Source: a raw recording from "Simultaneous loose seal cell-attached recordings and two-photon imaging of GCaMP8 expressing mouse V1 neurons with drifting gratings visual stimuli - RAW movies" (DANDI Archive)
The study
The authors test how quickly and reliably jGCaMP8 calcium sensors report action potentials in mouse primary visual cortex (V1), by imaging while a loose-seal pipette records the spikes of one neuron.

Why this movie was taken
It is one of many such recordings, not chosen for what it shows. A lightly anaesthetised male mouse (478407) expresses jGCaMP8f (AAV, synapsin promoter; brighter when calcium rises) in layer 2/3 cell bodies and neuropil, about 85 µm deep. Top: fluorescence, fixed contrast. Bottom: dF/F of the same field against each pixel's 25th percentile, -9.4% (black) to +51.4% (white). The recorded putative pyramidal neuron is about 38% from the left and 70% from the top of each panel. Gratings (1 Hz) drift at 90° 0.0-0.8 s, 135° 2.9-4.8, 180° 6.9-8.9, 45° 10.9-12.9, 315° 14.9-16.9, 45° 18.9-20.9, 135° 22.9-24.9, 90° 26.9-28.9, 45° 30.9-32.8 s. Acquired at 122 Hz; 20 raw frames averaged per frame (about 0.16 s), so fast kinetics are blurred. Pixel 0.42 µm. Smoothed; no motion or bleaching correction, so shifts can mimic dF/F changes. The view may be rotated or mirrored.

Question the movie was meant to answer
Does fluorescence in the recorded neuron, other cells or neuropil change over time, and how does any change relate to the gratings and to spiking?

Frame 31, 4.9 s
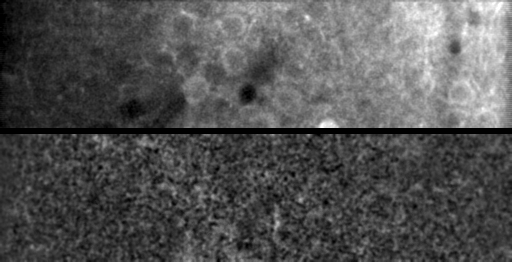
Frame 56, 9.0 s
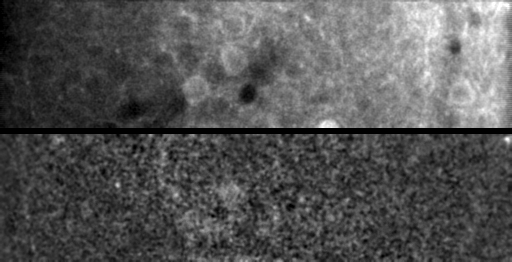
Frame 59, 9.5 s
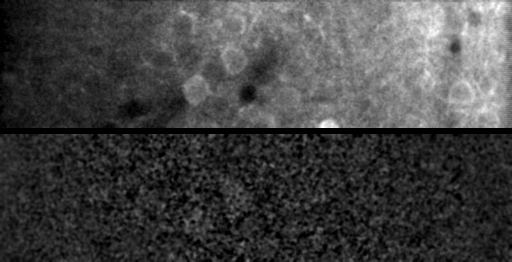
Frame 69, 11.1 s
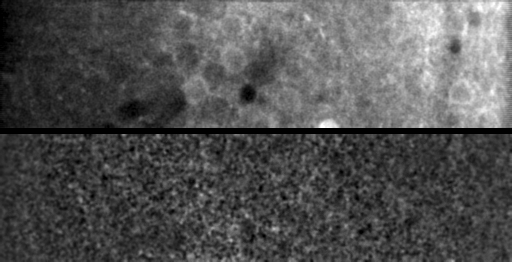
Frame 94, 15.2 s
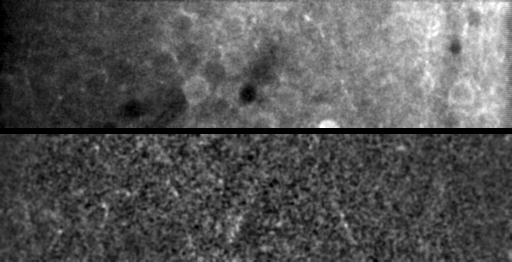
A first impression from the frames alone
Two large somatic calcium rises in the recorded neuron with no detected spikes. Frames: the soma rises to about 70% and 80% dF/F in two trials while adjacent somata stay near baseline, so movement is a poor explanation. Earlier notes record that the pipette detected no action potentials in this clip. Established: somatic jGCaMP8f rises of this size normally accompany several spikes. Inference: a lost seal, missed spikes or a mismatch between imaged and recorded cell is likeliest; spike-free calcium entry is the rarer alternative. The mismatch matters because this pairing is meant to be ground truth for the sensor, so mislabelled silent periods would bias calibration.

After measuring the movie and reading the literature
Recorded neuron lights up, but no spikes listed
A mouse visual-cortex neuron at the tip of a recording pipette brightened twice, much as other recorded neurons do during bursts of nerve impulses, yet the file lists no impulses; the likeliest reason, not tested because the voltage trace was unavailable, is that the impulses were missed or left out.

What could not be tested comes first: whether the neuron really fired no spikes. The empty spike list is a statement in the record, and no voltage trace was available.

The brightening itself is real. The soma rises 65% above baseline at 7.7 s and 72% at 12.5 s, against frame noise of 1.8%. A neighbouring cell stays below 7%, the field shifts by at most 0.15 px, and none of 549 same-sized discs elsewhere exceeds 39%. Averaging raw frames blurs such events but could not create them in one soma.

Does it look like spiking? In five other movies, 17 of 17 rises above 20% in the recorded neuron come with listed spikes; here 0 of 2 do. Decay times lie within those of seven spike bursts. After the peak the cell's centre outlasts its rim, as in seven of seven control bursts, and a process below the soma brightens beyond its surroundings. From eight bursts in three cells with the same sensor, at 3.7-8.1% per spike, the two events would equal very roughly 8-19 spikes each.

Several checks narrowed the claim. Gratings fill half the clip, so both events falling in gratings is unremarkable (26% by chance). A third rise of 17% is no larger than rises without listed spikes in two of the controls. Spike-free control time totals only 95 s, and one control reaches 29% without spikes if its outline is moved by 4 px. The controls show what spikes look like but include no proven spike-free calcium event.

A pipette-shaped shadow ends on this soma and still touches it near the end, so a visible withdrawal is unlikely and a wrong cell less likely. The resting centre-to-rim ratio lies within the range of four other cells, against damage.

The best explanation, at about 85% and inferred, is that this neuron fired and its spikes were not captured, detected or correctly filed. The mechanism is untested. Spike-free calcium entry stays at about 5%.

The passages I read of the source paper do not report this. Its event amplitudes start from detected spikes and so would not be affected; models fitted to whole traces might be, if this movie was used, which I could not determine. The nearest paper I opened, PMC8060029, dropped 145 of 213 recorded neurons at electrical quality control. All that is left as new is a caution about one movie: check its voltage trace before using its empty spike list as ground truth.

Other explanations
1. Pipette recording another cell (about 7%, counted within the 85%). For: a dark, weakly labelled soma at (220,105) lies near the tip. Against: the shadow ends on the imaged soma and the record places the cell there.
2. Clock or file mismatch (about 10%, within the 85%). A small offset within the clip would leave some spikes listed, and none is; a wrong or truncated file remains possible.
3. Genuine spike-free somatic calcium entry, such as a plateau or depolarisation block (about 5%). For: zero listed spikes; pixels cannot exclude it. Against: size, decay and spread match spike bursts, and no spike-free rise above 20% occurred in 95 s of controls. One control (rec_15986814) reached 16% without spikes, and up to 29% when its disc was shifted by 4 px, so contamination or unlisted events are not wholly absent there.
4. Pipette damage or mechanical calcium entry (about 3%). For: angular soma. Against: resting core/rim 0.90, within 0.80-0.91 of four other labelled somata; quick recovery.
5. Movement, focus or neuropil (under 1%). Against: shift at most 0.15 px, neighbour flat, neuropil at most 14%.
The remaining few per cent is unassigned.

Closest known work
PMC8060029 (opened), nearest: cell-attached recording with GCaMP6 imaging in mouse V1 layer 2/3; 145 of 213 neurons were eliminated at electrophysiology quality control (baseline stability, AP waveform and amplitude drift), and one more was excluded for a truncated electrical recording. Same preparation and same general weakness. Differs: other sensor, and no single large transient without spikes in the passages read. Left as new: only that this particular movie shows a mismatch.
PMC10060165 (opened): the source; gives jGCaMP8f responses to 1-5 APs, not this mismatch.
PMC12044035 (opened in passages): cell-attached ground truth in spinal cord; nothing on this mismatch there.
PMC7344171 (not opened): abstract ties loose-patch recording time in vivo to seal resistance.
PMC11630621 (not opened): plateau potentials in rat prefrontal layer 2/3 cells in slice; a lead for rival 3 only.

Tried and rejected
Motion, neuropil, clipping and repeated frames. Pipette withdrawal: shadow unmoved. Damage read from nuclear filling: core/rim like four other somata.
Dropped or narrowed on re-checking: grating locking (26% chance); the 17% third rise (controls have 3 unmatched crossings at 15%); rim lead at the peak (variable in controls). The process below the soma also rises to 23% at 27-29 s, but only 6.3% above neuropil, so it was kept. A dendrite above left also brightens at 27-29 s without the soma and was not used.
Control discs were placed by eye near the recorded positions; shifting them by 4 px leaves four of five controls below 19% when spike-free, the fifth up to 29%. Literature searches found nothing closer. A script failed part-way in a check and was rerun in a check.
Could the processing have made the rises? The movie is one plane, not a projection. Averaging 20 raw frames and smoothing blur and shrink fast rises but cannot make a rise in one soma alone; the rises are already in the top panel, so the dF/F baseline did not create them. The excerpt matters: it is the last part of a longer movie, so spikes elsewhere in this cell's recording were not seen.

